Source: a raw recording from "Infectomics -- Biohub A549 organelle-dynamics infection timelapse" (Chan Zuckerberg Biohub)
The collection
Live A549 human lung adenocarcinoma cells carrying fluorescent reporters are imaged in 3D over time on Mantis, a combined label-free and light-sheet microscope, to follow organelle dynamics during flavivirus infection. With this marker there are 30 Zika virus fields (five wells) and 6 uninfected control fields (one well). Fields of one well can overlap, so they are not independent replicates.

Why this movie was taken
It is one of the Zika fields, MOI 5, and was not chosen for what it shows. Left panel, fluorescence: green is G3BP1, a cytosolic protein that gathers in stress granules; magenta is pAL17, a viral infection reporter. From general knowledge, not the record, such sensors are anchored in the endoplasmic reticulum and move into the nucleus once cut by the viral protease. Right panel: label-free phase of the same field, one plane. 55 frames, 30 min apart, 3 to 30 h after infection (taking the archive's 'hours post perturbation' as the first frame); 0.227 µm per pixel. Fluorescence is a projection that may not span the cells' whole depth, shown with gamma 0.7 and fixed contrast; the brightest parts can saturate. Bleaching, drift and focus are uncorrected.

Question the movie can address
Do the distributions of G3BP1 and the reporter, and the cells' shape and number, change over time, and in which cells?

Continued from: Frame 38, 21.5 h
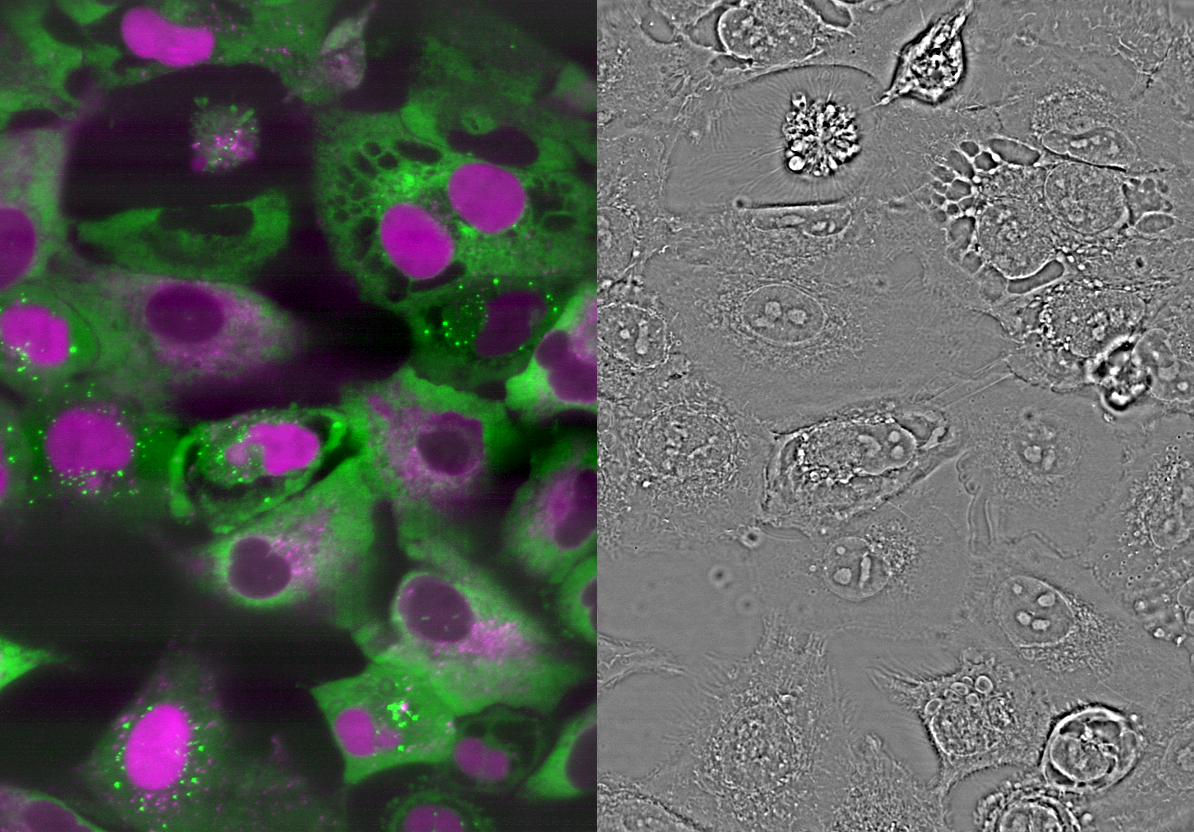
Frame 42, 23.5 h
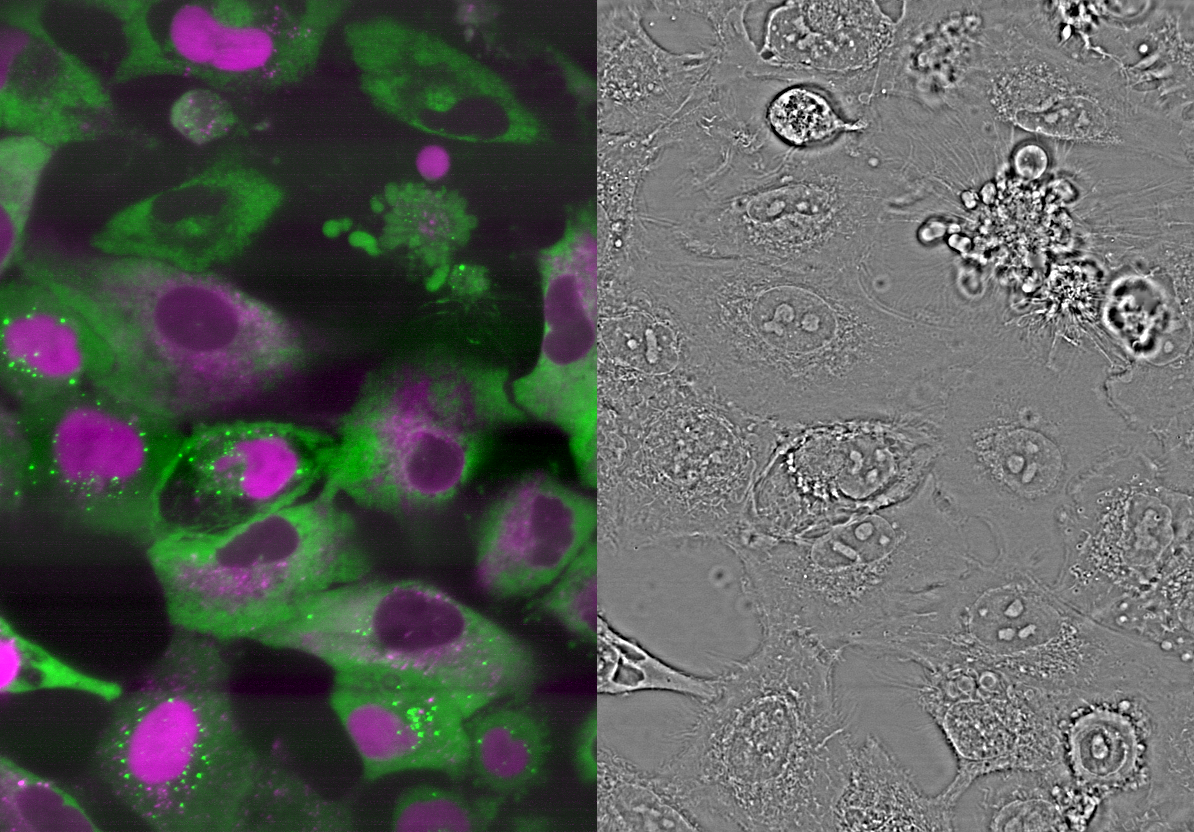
The binucleate cell is dying, about eight hours after its stress granules first appeared. It stays spread and vacuolated through 23.0 h, but by then both nuclei have shrunk, and fine G3BP1 foci are still present in a dimming diffuse pool. By 23.5 h it is a heap of blebs with a smooth pAL17-rich sphere beside it, either a condensed nucleus or a bleb holding released reporter. Vacuolation here came about six hours before an abrupt collapse. In other cells, Zika causes paraptosis-like death with swollen ER, but this blebbing also fits apoptosis.

The granule-bearing cell below collapses in the same half-hour, leaving foci and retraction fibres. Lost support or signals from its dying neighbour could have contributed, though coincidence is possible.

The lobed-nucleus partner keeps its granules and remains attached, its large G3BP1-poor spaces now crossed by thin strands. The lower daughter of the second division, its nucleus still dim, gains a few small G3BP1 foci, only tentatively a stress response. The first division's two daughters, nearly free of reporter, each gather G3BP1 into one rounded patch beside the nucleus, a pattern unlike scattered granules and of unknown cause.

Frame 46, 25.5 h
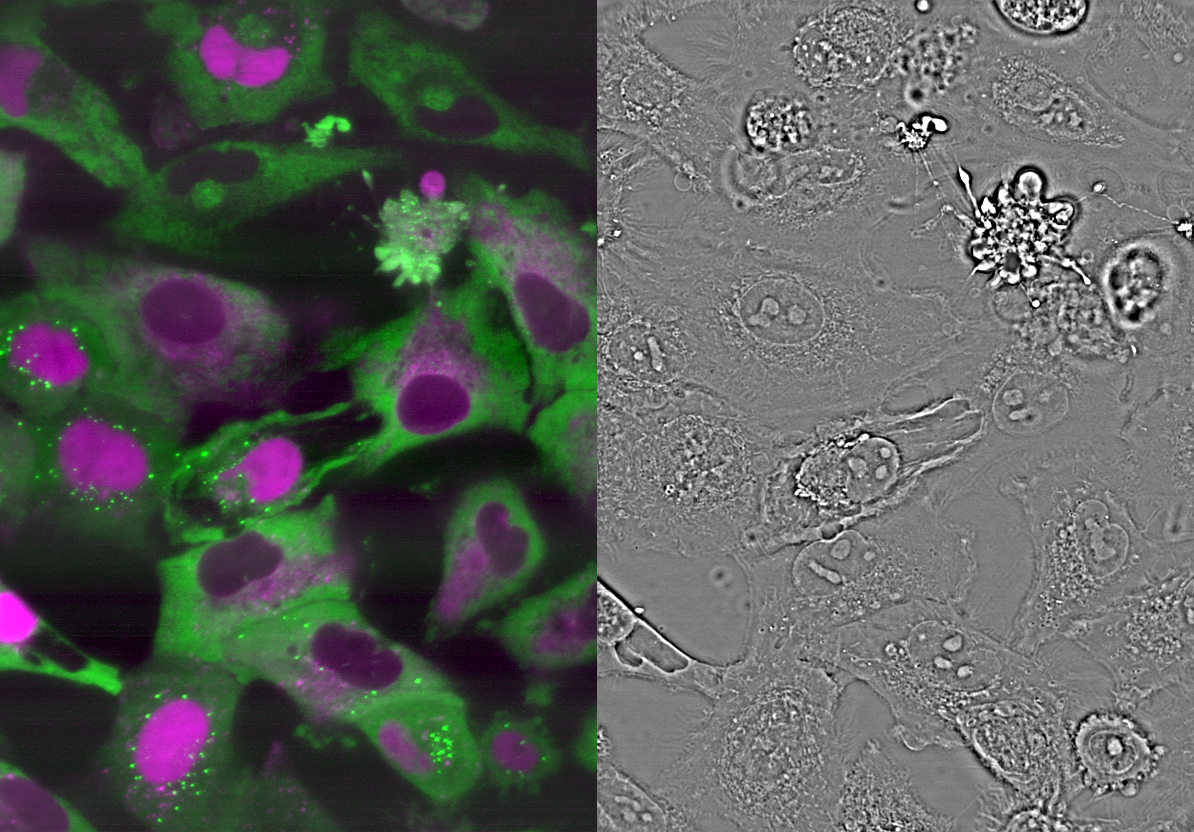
The lobed-nucleus partner is being hollowed and stretched but remains alive-looking, about five hours after its granules formed. From 24.5 h its G3BP1-poor space lengthens toward the neighbour on its right, a daughter of the speckled cell's division, leaving thin G3BP1 strands reaching that cell, while its pAL17-bright nucleus and granules persist. The neighbour shifts toward the vacated area over the same hours, so traction through a shared adhesion may add to vacuole swelling. A pAL17-bright cell at the lower-left edge also opens large G3BP1-free compartments split by strands.

The upper-left cell shows that vacuolation can reverse. Its compartments, open since 13 h, have shrunk away by about 24.5 h, leaving a well-spread cell with a bright nucleus and mostly smooth G3BP1. It may have reabsorbed or emptied them.

The dead binucleate cell's fragments sprawl at 24.0 h, then draw into a compact cluster by 24.5 h, and flanking survivors spread into its space. A rounded body in the upper sheet loses its crisp phase outline and most remaining G3BP1 at 25.5 h, probably membrane rupture, though detachment is possible.

The second division's lower daughter keeps its few foci while its nuclear pAL17 stays dim. Its nucleus, oval until 24.5 h, develops a cleft by 25.5 h without any division.

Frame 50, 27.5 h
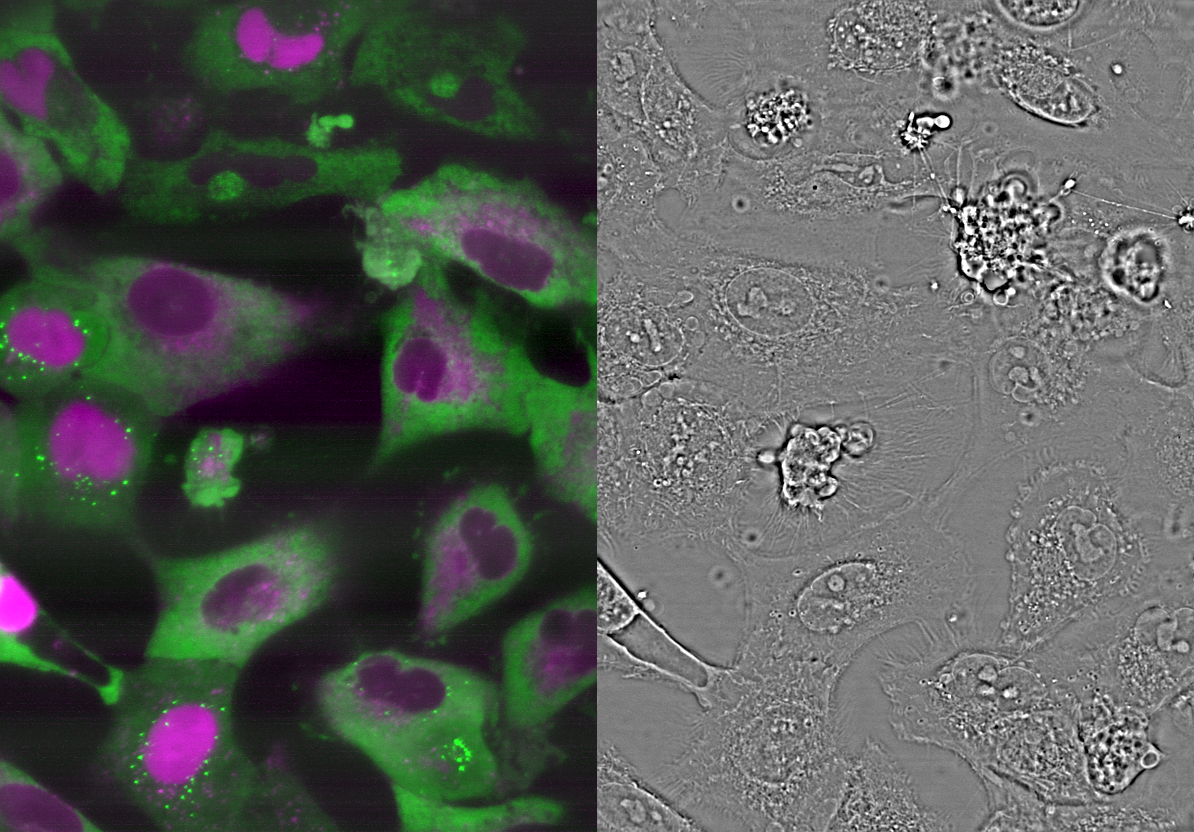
The lobed-nucleus partner has died, about seven hours after its granules formed. Its vacuolated body holds through 26.5 h. By 27.0 h the strands toward its right-hand neighbour are fraying, and half an hour later it is a small heap of blebs amid radiating fibres. Its bright pAL17 nucleus is no longer recognisable, while patchy G3BP1 remains. This repeats the binucleate cell's course: hours of vacuolation, then abrupt collapse. Loss of adhesion probably accompanied the collapse, but could also have helped trigger it.

The compact granule-bearing cell at lower right rounded smoothly at 26.0 h, as if for mitosis, but was blebbing by 26.5 h with its nuclear signal lost and no daughters, so this was death or a failed division. Beside it, the motile granule-bearing cell keeps its clustered foci, but its nuclear pAL17 fades between 26.0 and 27.5 h; nuclear leakage or cover by the neighbouring cell could explain that.

That neighbour, the second division's lower daughter, now has a fully two-lobed nucleus with no division behind it, so lobing can also arise in interphase, perhaps by pulling on the envelope.

The binucleate cell's remains lost their pAL17-rich sphere by 26.5 h and their G3BP1 dimmed while the blebs persisted, suggesting leakage through ruptured membranes.

The two granule-bearing cells at left remain spread, so granules do not set a fixed time to death.

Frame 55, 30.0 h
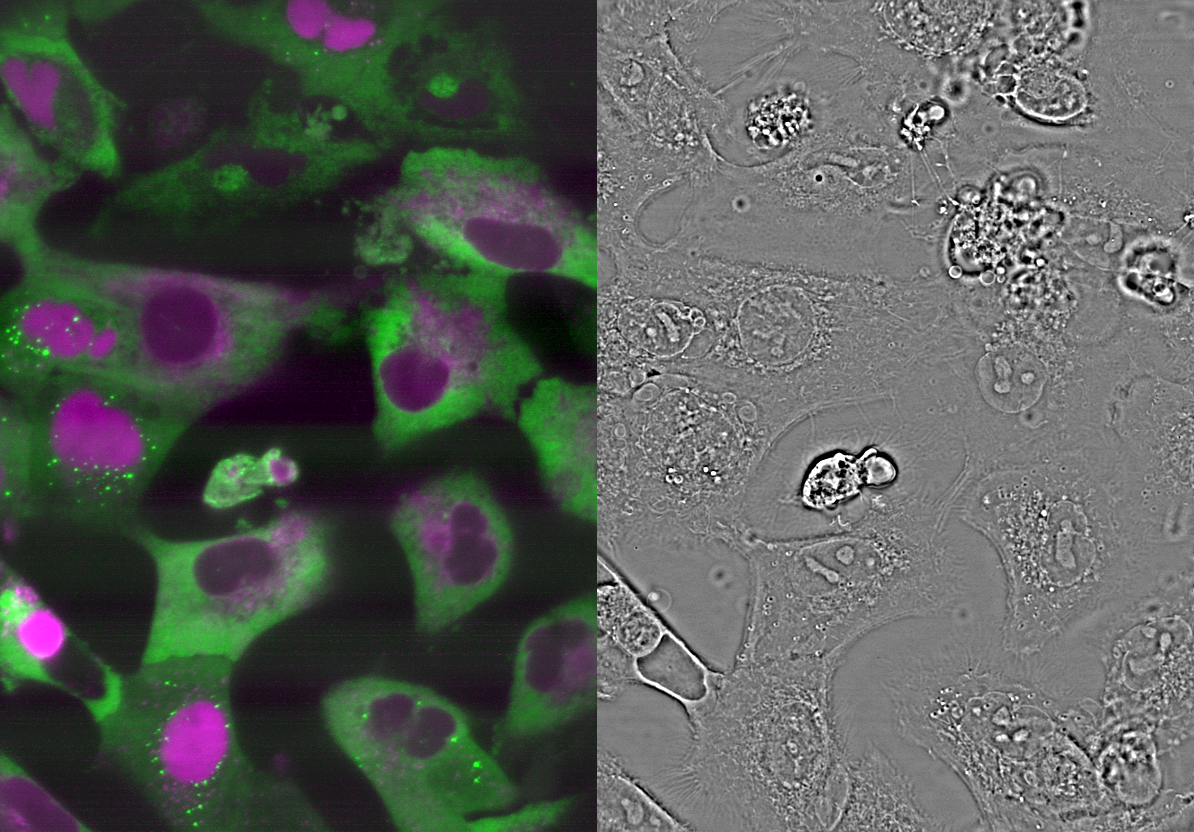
The lobed-nucleus partner's corpse kept remodelling for at least an hour after its collapse. It bristled with spikes at 28.0 and 28.5 h, then drew into a compact body by 29.0 h, probably through residual actomyosin contraction. It retains G3BP1, some still in foci, so its membrane is probably largely intact, whereas the binucleate cell's remains keep fading as if leaking. A pAL17-rich sphere appears in its bud by 29.5 h, perhaps reporter regathered in a nuclear fragment.

The upper of the two granule-bearing cells at the left edge is still spread, but its pAL17-bright nucleus gains a side bud at 28.5 h and becomes multilobed. Indentation is plausible, though early nuclear fragmentation is possible. Its lower neighbour shows only a shallow notch.

The first division's upper daughter, nearly free of reporter throughout, keeps its rounded G3BP1 patch and by 30 h shows G3BP1-free spaces and a dimmer cytoplasm. In so weak an expressor, a dim nucleus does not exclude infection.

By 30 h, granules, vacuoles and most deaths followed here have occurred in cells whose nuclear pAL17 rose first, while most dim neighbours stay spread. Two uninfected fields of the same experiment showed no comparable nuclear rise or granules. This fits asynchronous infection, though viral RNA was not measured and the controls come from one well.

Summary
Two linked processes are reported here: protease cleavage should send pAL17 into nuclei, while blocked translation condenses G3BP1 with stalled mRNAs. From 3 to 8 h the cells crawled and divided with smooth G3BP1, but nuclear pAL17 began rising in single cells: the upper-left cell from about 6.5 h, the edge cell by 8 h, the isolated and left-edge cells from about 8 h. Granules followed: the edge cell at 9.0 h, the left-edge cell at 11.5 h, the isolated and upper-left cells at 12.0 h, the left sheet cell at 13.5 h and the binucleate cell at 15.5 h, after its nuclei had tripled in signal. The lobed-nucleus partner's nucleus rose from about 11 h but its granules came only at 20.5 h. Vacuoles opened in the upper-left cell from 13 h, the binucleate cell from about 17 h and the partner by 20 h. Blebbing collapse took the edge cell (17.5 h), both daughters of the upper division (20.0 and 21.5 h), the binucleate cell (23.5 h) and the partner (27.5 h). Cells whose nuclei stayed dim mostly kept smooth G3BP1 and spread shapes, and one divided near 19.5 h. Infection advancing at different rates, with RNA sensing by PKR or RNase L, would fit, but neither was measured.

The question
Yes, in a subset of cells. Nuclear pAL17 rises 1.5- to 4-fold in cells that can be followed, and this precedes granules in at least six of them. In the second division's lower daughter it stays flat or falls, so the rise is not a field-wide change. G3BP1 moves from smooth cytoplasm into foci mainly, but not only, in those cells; that lower daughter gained a few foci at 23 h without a rise. Shape changes through vacuolation and blebbing collapse. Divisions add cells and deaths remove them, but migration across the field edges prevents a reliable net count. In two uninfected fields of the same experiment, nuclei did not brighten over cytoplasm, foci did not increase and the cells became crowded, so reporter expression or illumination alone is an unlikely cause. Those controls share one well, and viral RNA was not measured, so infection of each cell is inferred.

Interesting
1. G3BP1 foci may be of two kinds. In the edge cell large, irregular bodies at 9.0 to 9.5 h became small and round by 10.0 h, and the upper-left cell went from coarse to fine foci in half an hour. In A549 cells RNase L shrinks stress granules and makes small round G3BP1 bodies (PMC7008361). The shrinkage is clear, the identity is not; PABPC1 imaging, poly(A) RNA staining and RNase L- or PKR-knockout cells would decide.

2. Neither granules nor vacuoles set a death clock. The edge cell died about eight hours after granule assembly, while the isolated cell kept granules from 12.0 h to 30 h. The upper-left cell lost its granules within about an hour, carried vacuoles from 13 h until about 24 h, and was still spread at 30 h; the binucleate cell and the partner collapsed after six to seven hours of vacuoles. Recovery may depend on how far ER swelling goes. Few cells support this; an ER-lumen marker, caspase reporter and viral RNA staining would help.

3. Nuclear lobing is probably not a viral effect. It appeared after mitosis in the second division's upper daughter, but also arose between 24.5 and 26 h in the undivided lower daughter, and lobed nuclei are common in the uninfected fields. pAL17-rich membrane often sits in the notch, so centrosome or membrane pulling is plausible. I am fairly sure that infection is not required; lamin and centrosome imaging in reporter-free cells would test the mechanism.

